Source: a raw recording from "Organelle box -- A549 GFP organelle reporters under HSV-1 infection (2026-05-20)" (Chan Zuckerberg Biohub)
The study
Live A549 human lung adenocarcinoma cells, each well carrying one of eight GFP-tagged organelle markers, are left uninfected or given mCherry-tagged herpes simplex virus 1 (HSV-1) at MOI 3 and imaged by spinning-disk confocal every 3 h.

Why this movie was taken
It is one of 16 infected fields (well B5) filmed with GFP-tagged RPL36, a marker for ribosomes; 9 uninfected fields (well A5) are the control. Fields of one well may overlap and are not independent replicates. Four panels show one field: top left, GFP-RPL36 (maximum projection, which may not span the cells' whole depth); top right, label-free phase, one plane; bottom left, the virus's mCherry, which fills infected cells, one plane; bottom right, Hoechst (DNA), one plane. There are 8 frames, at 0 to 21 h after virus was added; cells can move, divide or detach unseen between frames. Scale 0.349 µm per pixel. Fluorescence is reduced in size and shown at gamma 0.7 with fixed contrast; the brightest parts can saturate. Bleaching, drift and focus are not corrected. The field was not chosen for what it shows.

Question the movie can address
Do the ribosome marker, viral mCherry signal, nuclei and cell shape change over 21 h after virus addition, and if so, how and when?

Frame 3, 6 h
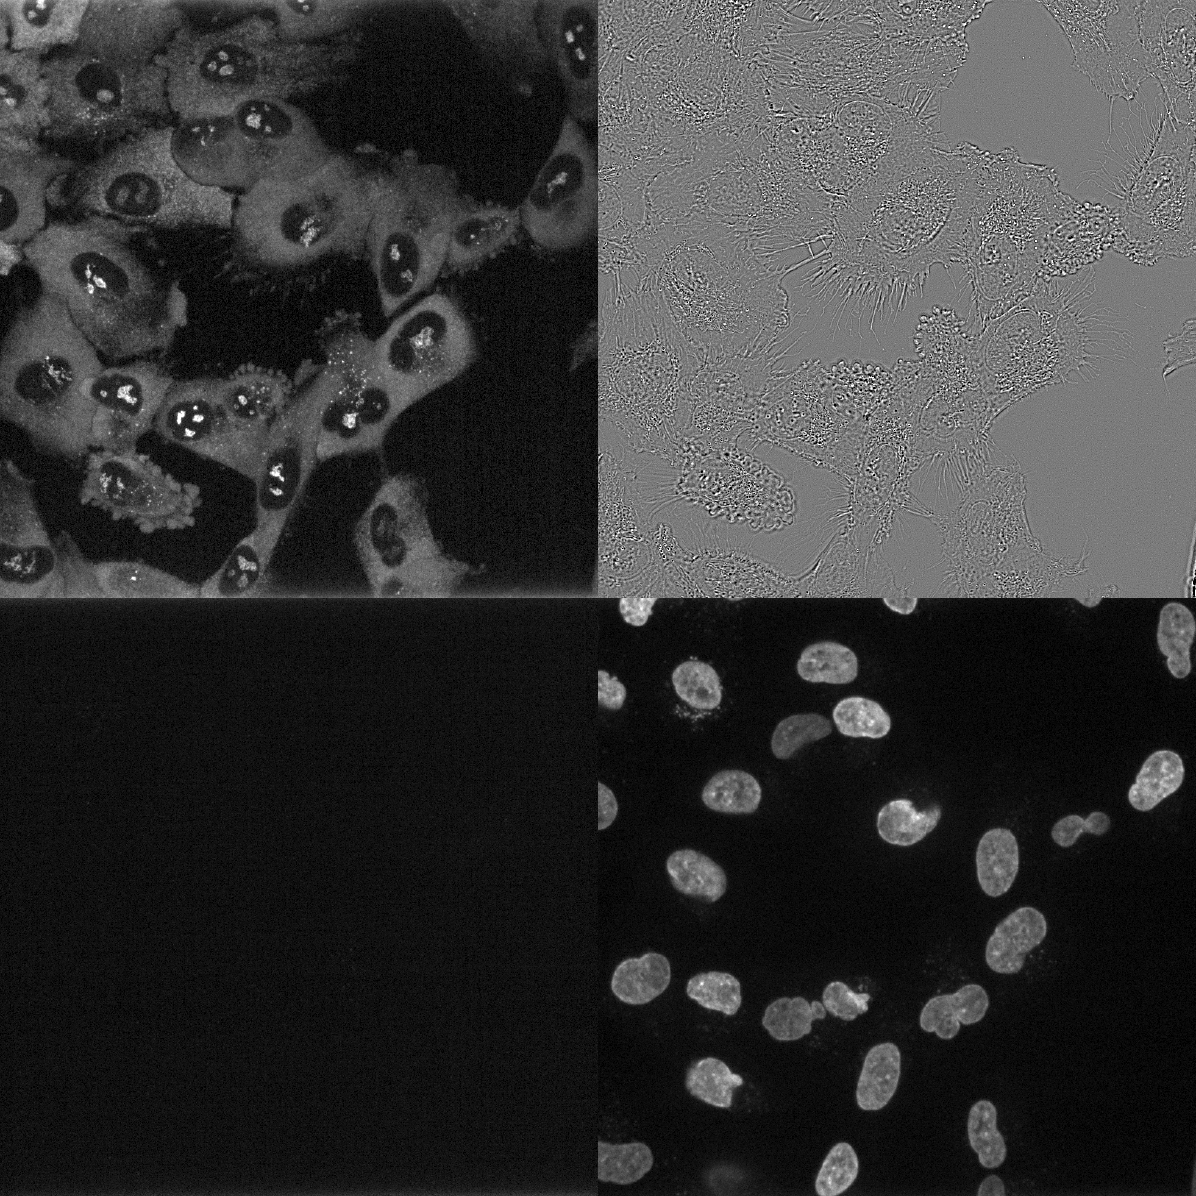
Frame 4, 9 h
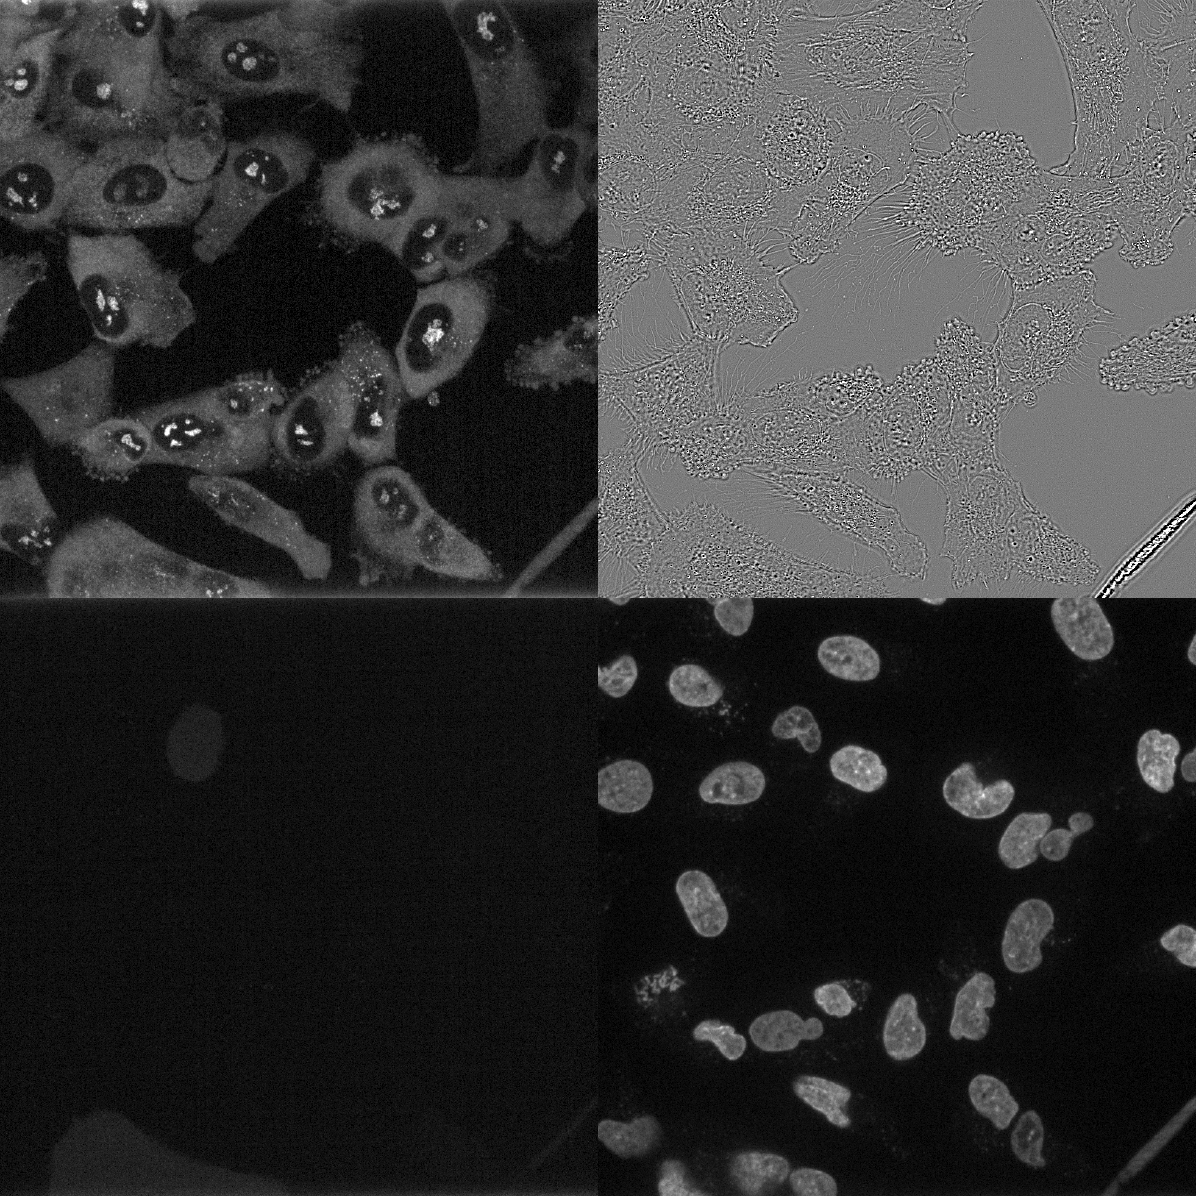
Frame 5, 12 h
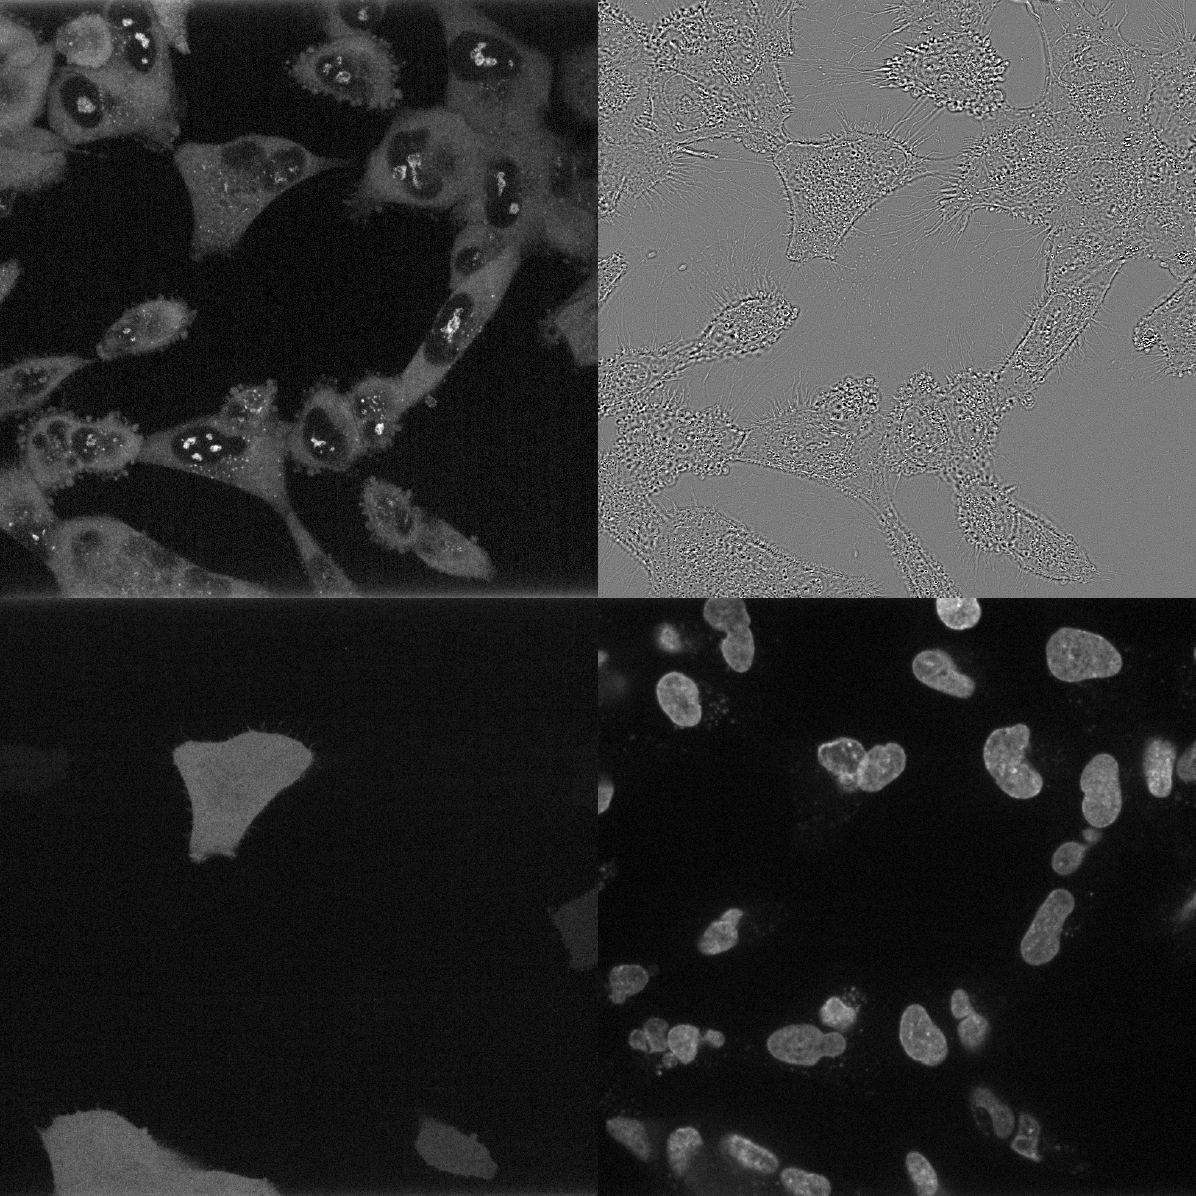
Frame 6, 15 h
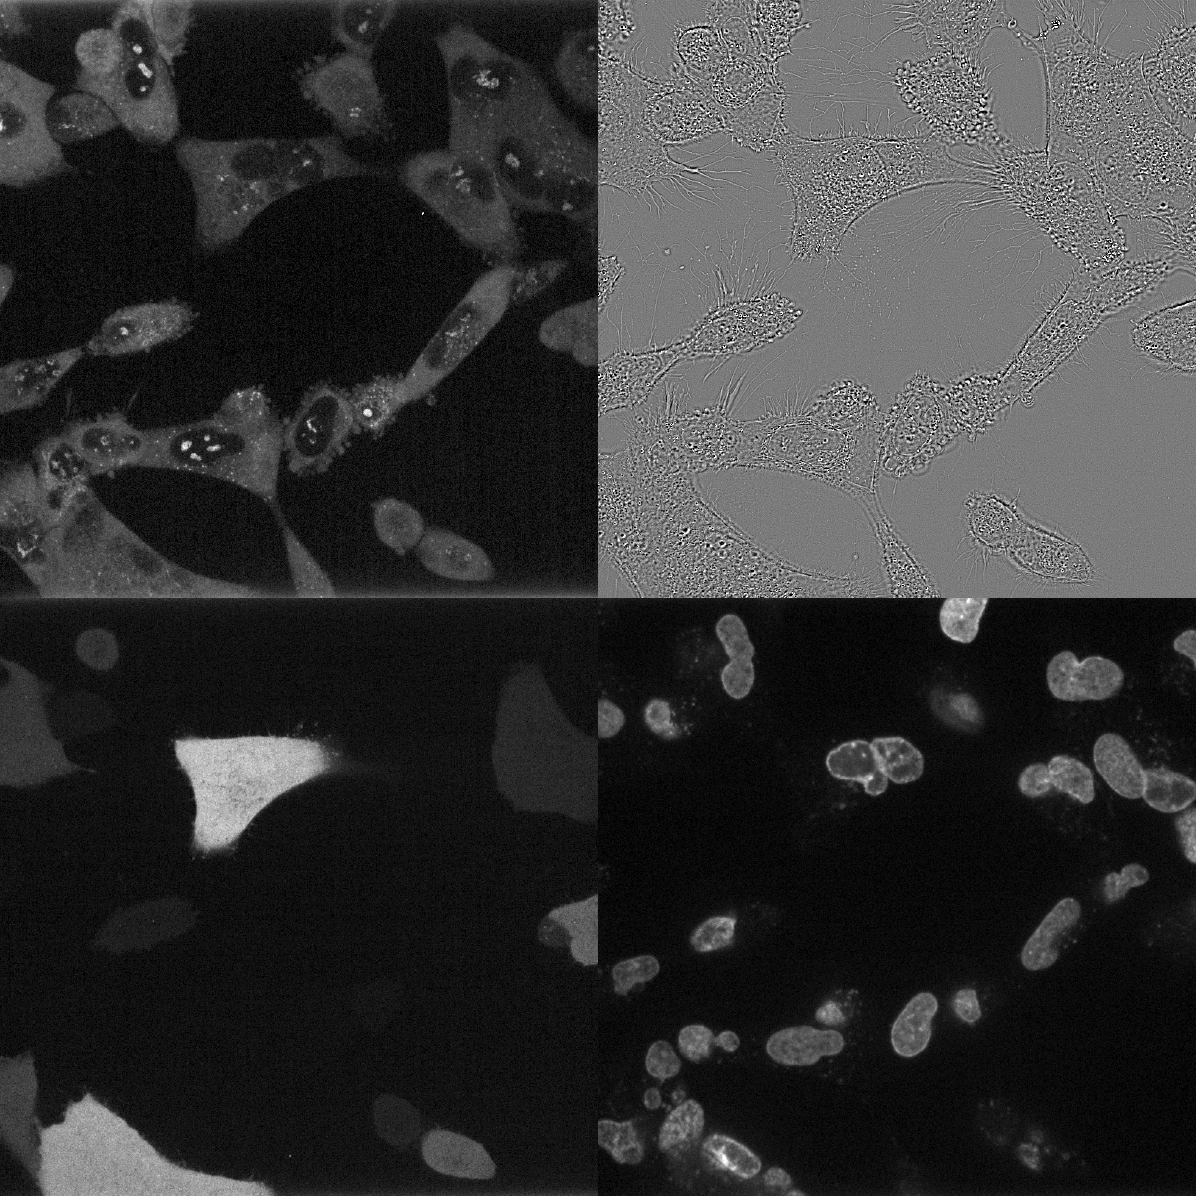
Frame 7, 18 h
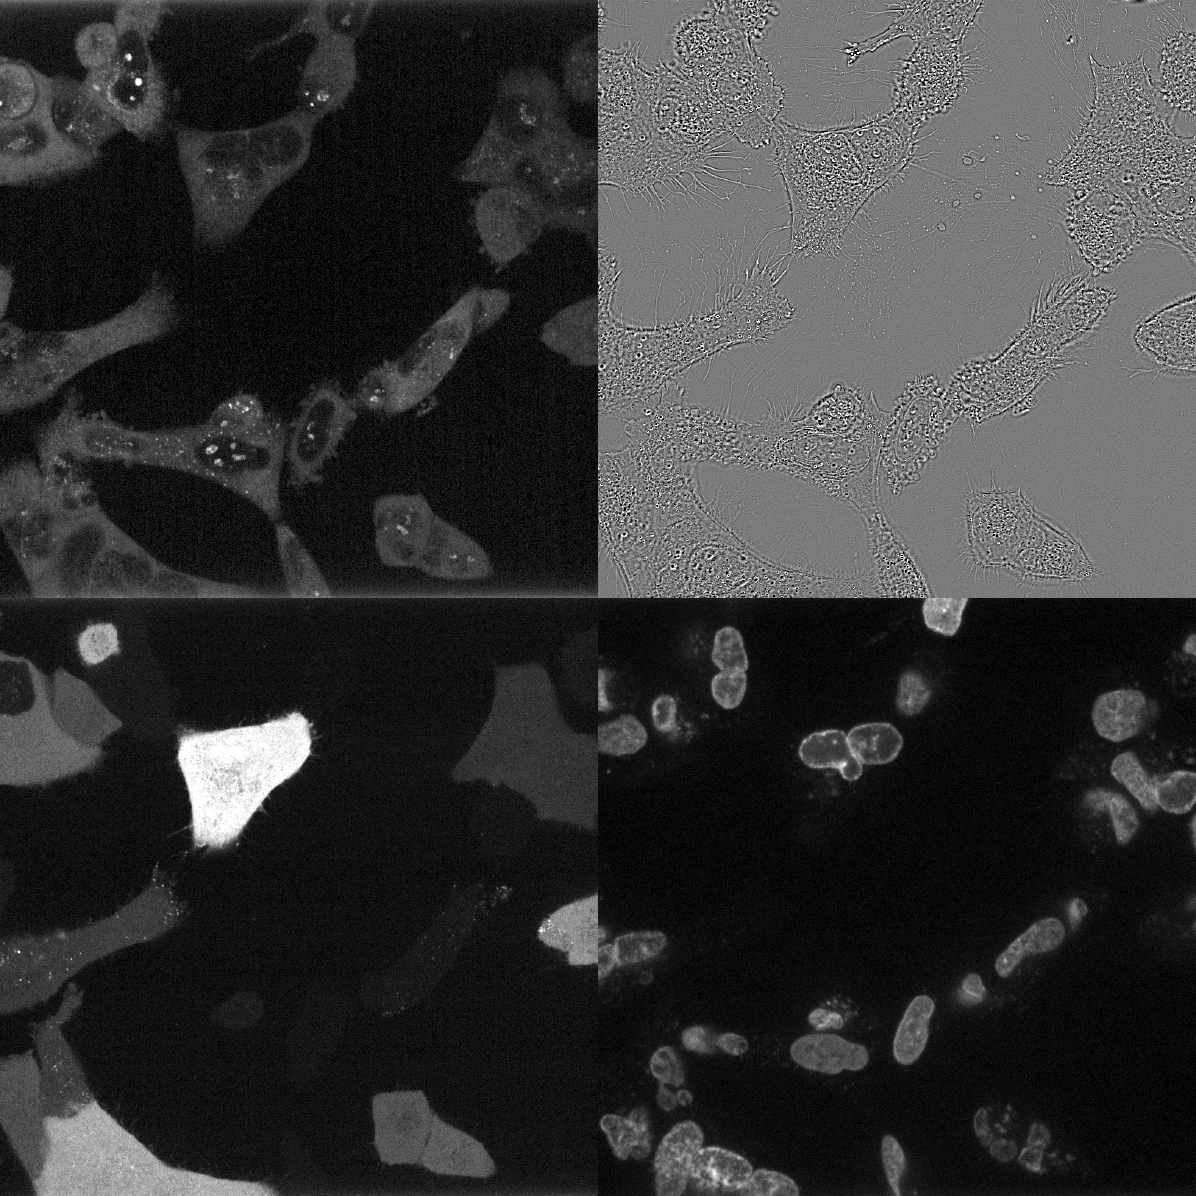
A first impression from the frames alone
Contraction and blebbing start before viral mCherry is detectable, and some cells respread smooth as mCherry rises. Seen: by 6 h cells retract, separate and carry RPL36-filled blebs with no mCherry above background. At 12 h blebbing is strongest in mCherry-negative cells, while the strongly positive cells are smooth and spread. The left pair and the lower-right pair lose most blebs and flatten by 18 h as their mCherry rises. Uninfected fields compared earlier spread instead. Known: blebs usually need actomyosin pressure, and alphaherpesvirus proteins such as US3 remodel actin. Inference: contact with virus or inoculum triggers contractility, and later viral gene products may relax it, so blebbing would be a transient phase rather than a route to death.

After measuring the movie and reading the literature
Infected cells shrink and bleb, some then smooth
After herpes simplex virus is added, lung cells shrink apart and many grow blister-like bumps before the virus's red marker is clearly detectable; all five tracked bumpy cells that later became strongly red were smooth by then, but cells that stayed dim did either.

What is missing comes first. Mock and UV-inactivated inoculum, myosin or ROCK inhibition, a US3-null virus and minutes-scale imaging are needed for the reader's mechanism; none can be run here. The cause of contraction and of bleb loss is untested.

What is seen: after HSV-1 was added the A549 sheet comes apart. Coverage falls in 4 of 4 infected fields and rises in 2 of 2 uninfected ones, at three thresholds. In 3 of 4 infected fields it has begun by 6 h with no detectable mCherry; in B5_12 it starts with the first mCherry at 9 h. Round RPL36-filled blebs are plain by 6 h on a cell whose mCherry equals background. There is one well per condition.

Strongly mCherry-positive cells have smoother edges. With a curvature measure that separates visibly blebby from smooth cells, 50% of negative, 27% of dim and 12% of strong edge was rough at 12 h, and negative exceeded strong in 4 of 4 fields at 12 and 15 h. The difference shrinks later and reverses in one field at 21 h with one threshold.

Single cells are less orderly. Of 9 tracked blebby cells, 4 smoothed as mCherry rose, 3 smoothed before or without clear mCherry, and 2 stayed blebby, one with weak mCherry. All 5 that became strong were smooth by then, against 2 of 4 that stayed weak; that is not significant (p = 0.17). I chose the cells by eye, and identity between frames is inferred. Respreading is clear in a few cells, modest for the lower-right pair (1071 to 1180 µm2) and not general.

Could image handling make this? GFP is a projection, so blebs of different heights are flattened onto the outline and blebs above the cell are hidden; a flatter cell could look smoother. It would not create round blebs lasting several frames. mCherry is a single plane, so weak signal in a thick cell could be missed; cell A was already about 2 grey levels above background while blebby. GFP dimming makes late coverage an underestimate, but controls do not lose coverage. Frames 3 h apart can miss bleb cycles.

By inference, the likeliest account is early cytopathic contraction seen ahead of a slow reporter; HSV-1 reporter onset varies by over 3 h. Selection, time alone and inoculum effects remain. Vaccinia is the nearest known case: contraction, blebbing, then respreading, by RhoC-ROCK. HSV-1 cytopathic change and surface roughening are reported, as are US3 stress-fibre loss and pUL7-pUL51 adhesion support. What I did not find in print is HSV-1 blebbing aligned to reporter onset per cell. The record says nothing on it.

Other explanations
1. Selection rather than transition (about 35% as main cause of the edge difference): fast expressers may never bleb. For: the bright triangular and large lower-left cells are smooth when first clearly positive; 3 of 9 smooth without mCherry. Against: 4 of 9 tracks do change as mCherry rises.
2. Blebs end with time whatever the virus does (about 25%): D, F2 and H. Against: E and G stay blebby to 21 h; pooled negative edges do not smooth with time (0.50 at 12 h, 0.47 at 21 h).
3. Inoculum, bystander or well effect as cause of contraction (about 20%): no mock inoculum, one well per condition. Not excluded.
4. Dying or abortive cells (about 20% for G and H): small and near-negative; but G does not fragment in 9 h.
5. Imaging artefact (under 5% for the blebs): see the argument on projection in the full report.

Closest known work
Nearest: PMC5425256 (opened at passages): vaccinia makes HeLa and U-2 OS cells contract and bleb, maximal near 3 h 40 min, then respread as viral F11 is lost, by RhoC-ROCK. Same order; differs in virus, cell, time scale and proven cause. It says contraction and blebbing are common in many viral infections. Left as new: only the HSV-1/A549 case and the per-cell alignment of blebs to the viral reporter, 9 cells.
PMC6249643 (opened at passages): HSV-1-GFP in HeLa, cytopathic effect from 8-10 h and surface roughening at 16 h; no bleb-to-reporter alignment in passages read.
PMC5215335 (opened at passages): HSV-1 pUL7-pUL51 stabilises focal adhesions; mutants round faster; a candidate for flat late cells.
PMC5086611 (opened at passages): US3 breaks down stress fibres in EHV-1 and is cited for other alphaherpesviruses; no blebs in passages read.
PMC5671993 (opened at passages): HSV-1 mCherry onset varies by over 3 h; no shape data in passages read.
PMC5676043 (opened at passages): HSV-1 tracking with cell shape as predictor of expression; no blebbing in passages read.
PMC6570482 (opened, no match for bleb, morphology or contract).
PMC2882321 (opened, only a reference matched; abstract): ICP0 dismantles microtubules, an untested route to contraction.

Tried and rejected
Opening-residue per edge length: not validated; gave the opposite sign in B5_8 at 15 and 21 h (strong 0.394 and 0.282, negative 0.102 and 0.060) and in B5_10 at 15-21 h, because it counts frayed dim edges. Lobe counting: failed its positive control. First curvature version: contours ran through background; fixed with an intensity floor, rechecked without frame edges and at a second threshold. Infected-versus-control roughness rejected: uninfected gap edges also score 0.4-0.8 rough, so the measure is not bleb-specific. Area per nucleus as proof of contraction rejected: it also falls in controls by crowding.

